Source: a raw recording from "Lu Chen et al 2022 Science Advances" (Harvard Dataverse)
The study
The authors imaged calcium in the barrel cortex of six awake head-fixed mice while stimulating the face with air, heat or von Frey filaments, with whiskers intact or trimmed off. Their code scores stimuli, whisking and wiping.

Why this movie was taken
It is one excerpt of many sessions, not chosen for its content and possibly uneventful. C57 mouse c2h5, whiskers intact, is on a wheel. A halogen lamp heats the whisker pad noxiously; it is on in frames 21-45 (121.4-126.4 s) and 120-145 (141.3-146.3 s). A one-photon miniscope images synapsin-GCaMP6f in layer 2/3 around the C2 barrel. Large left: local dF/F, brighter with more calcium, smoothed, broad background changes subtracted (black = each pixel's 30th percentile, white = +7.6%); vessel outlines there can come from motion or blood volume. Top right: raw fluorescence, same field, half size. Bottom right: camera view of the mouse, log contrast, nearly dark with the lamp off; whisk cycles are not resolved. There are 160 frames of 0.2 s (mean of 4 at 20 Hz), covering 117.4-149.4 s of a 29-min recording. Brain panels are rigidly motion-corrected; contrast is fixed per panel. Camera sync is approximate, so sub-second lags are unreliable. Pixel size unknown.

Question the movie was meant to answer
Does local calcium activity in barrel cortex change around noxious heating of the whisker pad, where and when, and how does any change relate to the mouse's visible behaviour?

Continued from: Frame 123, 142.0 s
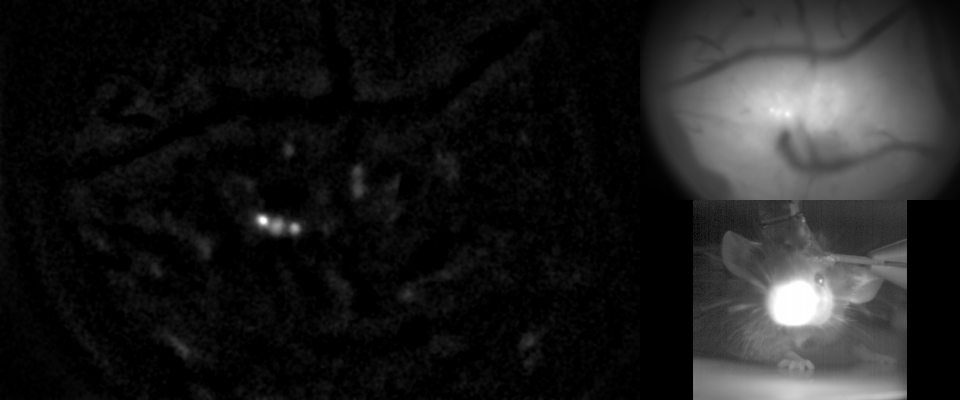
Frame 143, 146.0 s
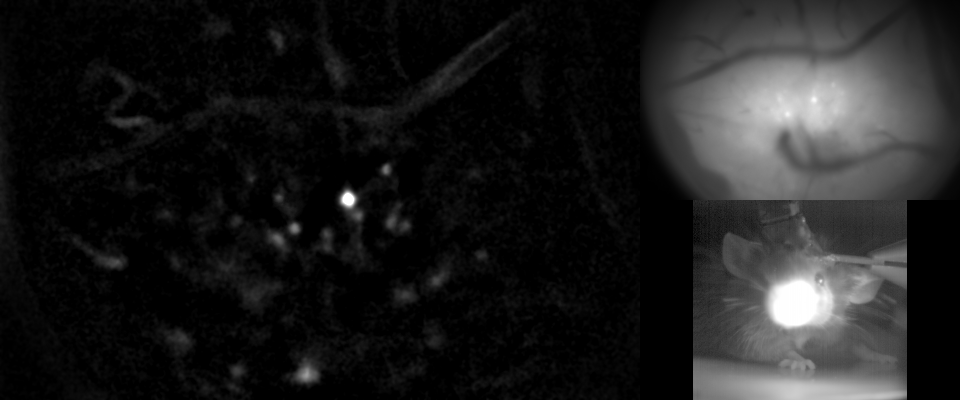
Layer 2/3 replaces its carried-over ensemble with a wider, changing set of cells while the heated mouse becomes almost motionless. Two members of the old row fade from 142.6 s; the third flares again at 142.8 s before fading. A cell above the row and another just below become very bright by 143.2-143.4 s, as scattered outlying sources also turn on. Across the central region, the group that formed the first heating's early ensemble brightens next, again led by the same compact cell, at about 144.0 s. A patch between these groups peaks near 144.6 s. By 145.4 s a new cell nearby reaches the display ceiling.

The forepaw stays planted from before 142.6 s. The whiskers move until about 143.2 s, then stay sharp and fixed to 145.8 s apart from a small shift near 144.2 s. Running is therefore excluded and visible whisking largely so for the later recruitment, and the one-sided diffuse rise that accompanied movement does not build. One to four seconds of warming makes nociceptive drive more plausible here, although arousal, freezing itself or spontaneous turnover could suffice; elsewhere, few layer 2/3 cells in the barrel field responded to noxious pad heat (PMC9243138).

The upper vessel lightens by 145.4 s, consistent with blood volume falling after the earlier movement.

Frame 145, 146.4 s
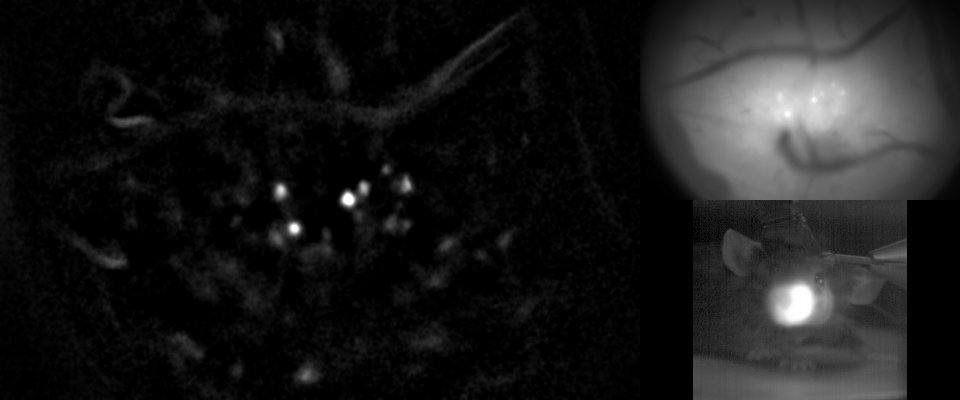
Layer 2/3 recruits more cells just as the mouse stops holding still and the lamp goes off. The cell at the display ceiling stays there. Across from it, one source begins to rise at 146.0 s, with the lamp still fully on, and another joins at 146.2 s; both are strong by 146.4 s. Two more on its other side brighten abruptly by 146.4 s, while the small source between them and the upper vessel fades, as does the lower-edge source. The raw image shows the new cells too and does not dim with the lamp, so this is probably real GCaMP6f calcium.

The whiskers leave their fixed position at 146.0 s, the ear outline changes by 146.2 s, and by 146.4 s a second forepaw stands on the wheel beside the first, so stepping is beginning. The first rise coincides with that whisker movement rather than with lamp-off. Movement, whisking or arousal could therefore recruit these cells, with still-warm skin a possible addition; imprecise sync cannot say which came first. The diffuse one-sided brightening has not yet built up. Neither paw reaches the snout, so wiping is not the explanation.

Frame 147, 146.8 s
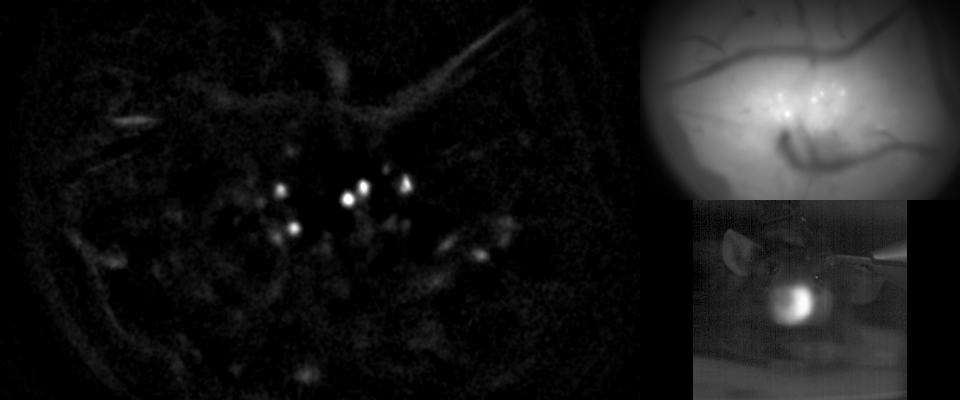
Layer 2/3 activity keeps building as the lamp fades and the mouse steps. The two cells that switched on last strengthen by 146.6 s and stay bright, so their rise was not a brief flicker. Farther out on that side, another compact source turns on at 146.6 s, and diffuse activity grows beside it by 146.8 s. The long-bright cell and the lower cell of the pair across from it dim slightly, while the lower-edge source fades. Among compact cells, recruitment is therefore shifting toward one side of the field, probably through fresh firing in some while GCaMP6f calcium decays in others.

Over the opposite side, the raw fluorescence rises diffusely from about 2% to 8% between 146.4 and 146.8 s, with about half that rise elsewhere. It is the same one-sided brightening that came with earlier stepping, so it probably reports movement-related neuropil and out-of-focus calcium; the curved edges that emerge there in local dF/F border this rise and are poor evidence of single cells. The forepaws change position in every frame and the body-wheel gap closes. Running, whisking or arousal could drive this late recruitment as readily as still-warm skin; no wipe is visible.

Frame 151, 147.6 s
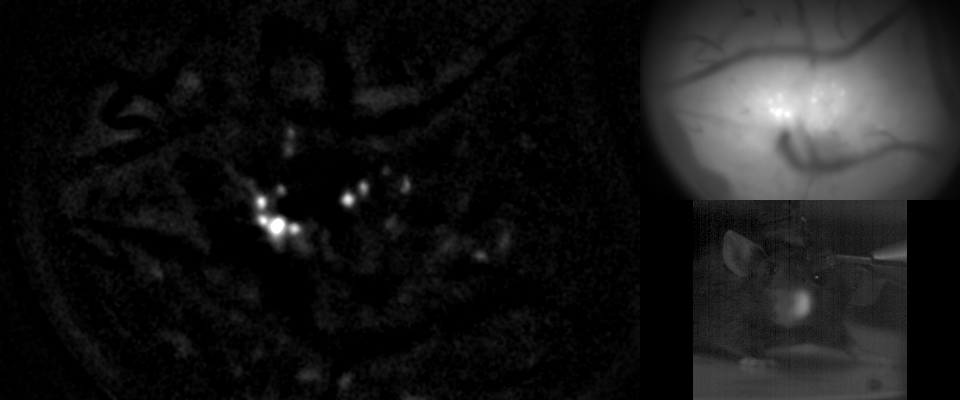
Layer 2/3 re-recruits a tight cluster about a second after heating ends, while the cells that led at lamp-off wind down. Beside the pair across from the long-bright cell, diffuse activity rises at 147.0 s and resolves into three compact sources by 147.4 s, one reaching the display ceiling by 147.4-147.6 s. These occupy the same places as the cluster that dominated near 127.3 s, so the same neighbouring cells probably fire again at the matching stage after both heatings. The original pair and the cells on the other side dim, so the shift toward that far side that I described at 146.8 s has reversed. The raw image shows the new activity too, and this opposite behaviour argues against focus change alone.

Shared input or local excitation probably recruits these neighbours, possibly with early neuropil activity. The diffuse one-sided brightening peaks at 147.0 s, just before them. The forepaws step and the body-wheel gap changes throughout, so running or arousal could supply that drive as well as still-warm skin; no wipe is visible.

The upper vessel darkens from 147.2 to 147.6 s, again after movement, consistent with rising blood volume.

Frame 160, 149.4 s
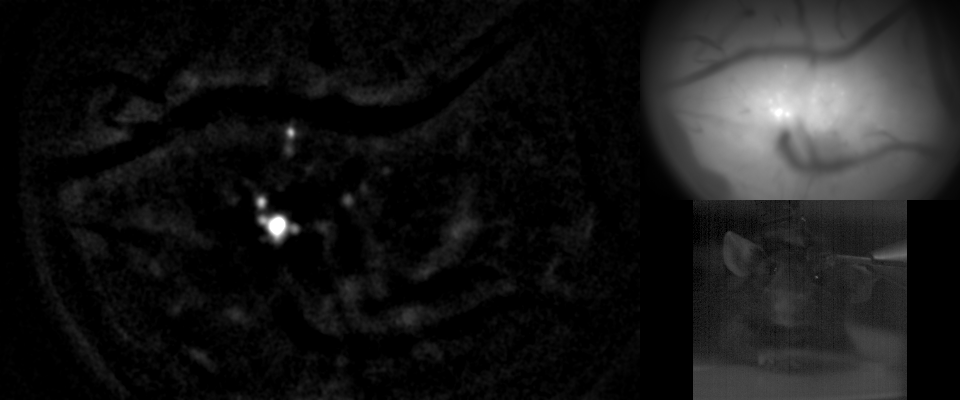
Layer 2/3 narrows its activity to one persistent focus about three seconds after the second heating, while the mouse keeps stepping. The brightest source in the late cluster stays at the display ceiling, implying continued firing, though saturation hides its course and it may contain several cells. One neighbour dims, rebounds at 148.8 s and fades again, while the long-bright cell across from them declines steadily with its companions. A compact source near the upper vessel re-brightens sharply at 148.8 s and persists, so new firing accompanies this decay.

The forepaws and the body-wheel gap keep changing between frames, and the one-sided diffuse fluorescence, which had eased by 148.4 s, rises again to about 10% by 149.0 s. Running or arousal could therefore sustain these cells as readily as warm skin; no wipe is visible. Both large vessels darken, most clearly the upper one, consistent with rising blood volume, so the curved bands flanking the lower vessel are poor evidence of neuronal calcium.

The lamp's glow on the snout decays to its pre-heating level by about 148.5-149 s, so the late activity outlasts the light. Both heatings were followed by recruitment of the same cluster, but accompanying movement leaves a heat-specific cause unproven.

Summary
Layer 2/3 neurons around the C2 barrel combine whisker and facial input, arriving through brainstem and thalamus, with local excitation, inhibition, movement and arousal signals. GCaMP6f reports their firing with a lag. Small groups of cells were active in turn throughout, including in the resting mouse before heating. During the first heating (121.4-126.4 s), a local ensemble formed from first light, before the first step. When stepping began (about 122.0 s), diffuse fluorescence rose about 12% over one side of the field and 4% elsewhere within 0.6 s, and cells joined at scattered sites. Running continued to about 130 s, past lamp-off; a tight cluster dominated near 127.3 s, and several cells rebounded together around 130.1 s. At rest, activity became sparse by 138.7 s. Movement from 139.3 s brought a new ensemble and the diffuse rise without heat. In the second heating (141.3-146.3 s) the mouse became almost motionless, yet a wider set of cells switched on from 142.6 s. Whisker movement resumed at 146.0 s and stepping by 146.4 s; more cells and the diffuse rise followed, the same tight cluster returned by 147.4 s, and one focus persisted to 149.4 s.

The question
The movie answers this partly. Calcium changes around both heatings, mainly in compact sources between the large vessels, at 121.2-127.5 s and 142.6-147.6 s. Most of the first change goes with light onset and then running, and a similar activation arose with movement alone at 139.7-141.1 s. The best candidate for a heat contribution is 143.4-145.8 s: cells were recruited 2-4 s into warming with the forepaw planted and the whiskers visibly almost still, so running is excluded and whisking unlikely. In the same mouse with whiskers trimmed, a second heating with planted paws was also followed, 1-3 s after first light, by a rise from about 5 to 20 active sources. Not every session shows this: another mouse that stayed still showed no clear rise. Arousal, freezing and spontaneous turnover remain possible, and in other work few layer 2/3 barrel-field cells responded to noxious pad heat (PMC9243138). Recruitment after lamp-off accompanied stepping. No wipe was visible. Few heatings and approximate sync prevent a firmer answer.

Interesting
The same small cluster is reused. Its pattern near 127.3 s, about a second after the first heating, almost matches that at 147.6 s, about a second after the second (correlation 0.94), and parts of it were active at 142.0 s. It could be a strongly connected or shared-input group, driven by running or by cooling skin. I am confident of the match in place, less of cell identity. Cell extraction across the full session, comparing running bouts with and without heat, would test it.

The diffuse fluorescence rise began within a fraction of a second of stepping in all three movement bouts and was always strongest on the same side, but did not build while the heated mouse was still. It probably reports movement-related calcium in neuropil or a neighbouring cortical area. I am fairly sure of the pattern, not of its source; widefield imaging with a calcium-independent reference and wheel tracking would test it.

The upper vessel darkened after each movement, near 123, 141 and 147 s, deepening in raw contrast from about 28% to 33% the first time, and recovered slowly at rest. Vessels elsewhere stayed sharp, so movement-linked blood volume is likelier than a focus shift. Reflectance imaging would settle it.

